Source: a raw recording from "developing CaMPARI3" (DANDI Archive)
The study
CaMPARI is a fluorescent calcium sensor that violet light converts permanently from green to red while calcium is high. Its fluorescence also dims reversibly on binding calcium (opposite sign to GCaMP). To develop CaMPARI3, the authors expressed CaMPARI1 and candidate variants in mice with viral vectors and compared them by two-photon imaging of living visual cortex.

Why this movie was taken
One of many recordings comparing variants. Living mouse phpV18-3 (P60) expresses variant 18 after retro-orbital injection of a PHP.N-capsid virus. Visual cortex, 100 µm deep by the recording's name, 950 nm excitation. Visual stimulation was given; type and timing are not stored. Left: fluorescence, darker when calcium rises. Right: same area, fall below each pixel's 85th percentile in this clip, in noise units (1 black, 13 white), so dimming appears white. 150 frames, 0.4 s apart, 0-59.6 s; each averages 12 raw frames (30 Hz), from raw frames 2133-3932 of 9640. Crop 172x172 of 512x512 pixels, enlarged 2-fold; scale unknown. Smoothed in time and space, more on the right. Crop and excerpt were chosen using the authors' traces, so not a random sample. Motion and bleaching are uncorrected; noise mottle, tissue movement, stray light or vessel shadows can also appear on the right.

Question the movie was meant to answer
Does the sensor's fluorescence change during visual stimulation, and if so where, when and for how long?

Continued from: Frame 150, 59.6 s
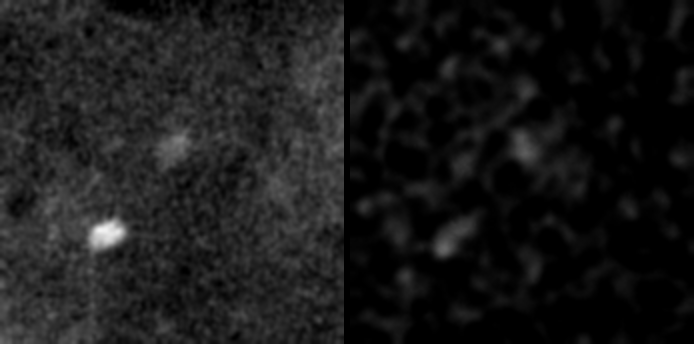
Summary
Firing neurons admit calcium through voltage-gated channels, calcium binds the CaMPARI variant and dims it, and fluorescence returns as calcium is cleared and the sensor unloads. The movie shows only the dimming; spikes and clearance are inferred. One bright cell, probably a neuron, gave the only strong response. It dimmed from about 35 s, was about a quarter darker at 37.2 s, stayed almost a fifth dimmer until 39.2 s and recovered by about 43 s. A weaker episode ran from about 11 to 18 s, roughly 13-15% deep. Shorter dips of about a tenth came near 4.4, 20.8, 27.2, 45.6 and 49.6 s. The neuropil darkened in all of these, so part of each is shared, through depth movement, blood or network activity. The fainter cell dimmed briefly at 34.8-35.6 s, just before the bright cell's steep fall, then never regained its earlier level; it also lost brightness slowly through the clip. Dimming from about 58 s was unresolved at the end.

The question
Partly. Fluorescence does change during the recording: the bright cell's soma dims for about 7-8 s (roughly 35-43 s) and recovers in place. The 37.6 s frame shows it best: the soma is still at the top of the map's scale while the neuropil has begun to recover. Baseline at 18.4 s and again at 44 s shows that the change is reversible, which excludes bleaching. The shared field dimming explains less than half of the peak loss, and sideways movement is under about half a raw pixel, so calcium is the likeliest cause; local movement in depth is not fully excluded. The 11-18 s episode is a weaker candidate. Stimulus timing is not stored, so the movie cannot show that vision evoked any response. One hint comes from comparison: in this and five other recordings of the study, neuropil brightness shares a weak 8 s rhythm when aligned to recording time. A published CaMPARI protocol used 4 s gratings followed by 4 or 8 s of grey (PMC9871923). Some shared dimming may therefore be visually driven, but gratings also dim calcium-insensitive GFP through blood (PMC12119086).

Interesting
1. The main response rose within about 2 s and decayed with a time constant near 3 s. CaMPARI1 releases calcium in vitro with one of about 3.4 s (PMC6202339), so sensor unbinding may set the tail and hide when firing stopped. I am fairly sure of the asymmetry, less of its cause, because variant 18's rate is unknown. Simultaneous electrical recording of spikes would separate the two.

2. The fainter cell dimmed slightly before the bright cell but did not share its deep response. Neighbouring cortical neurons often differ in visual tuning, but low expression or drift in depth could produce the same picture. Confidence in a real activity difference is low. Repeated, timed stimuli of several orientations, with a second calcium sensor of another colour, would test it.

3. The bright cell's thin process nearly lost its contrast at 12-16 s and 36-38 s, when the soma was darkest, and regained most of it by 38-39 s, before the soma. This could be dendritic calcium from backpropagating spikes, but a small loss of focus would look alike. The straight band at 36.4 s is weaker evidence. Faster, motion-corrected imaging at higher magnification, with a calcium-insensitive cell fill, would decide.

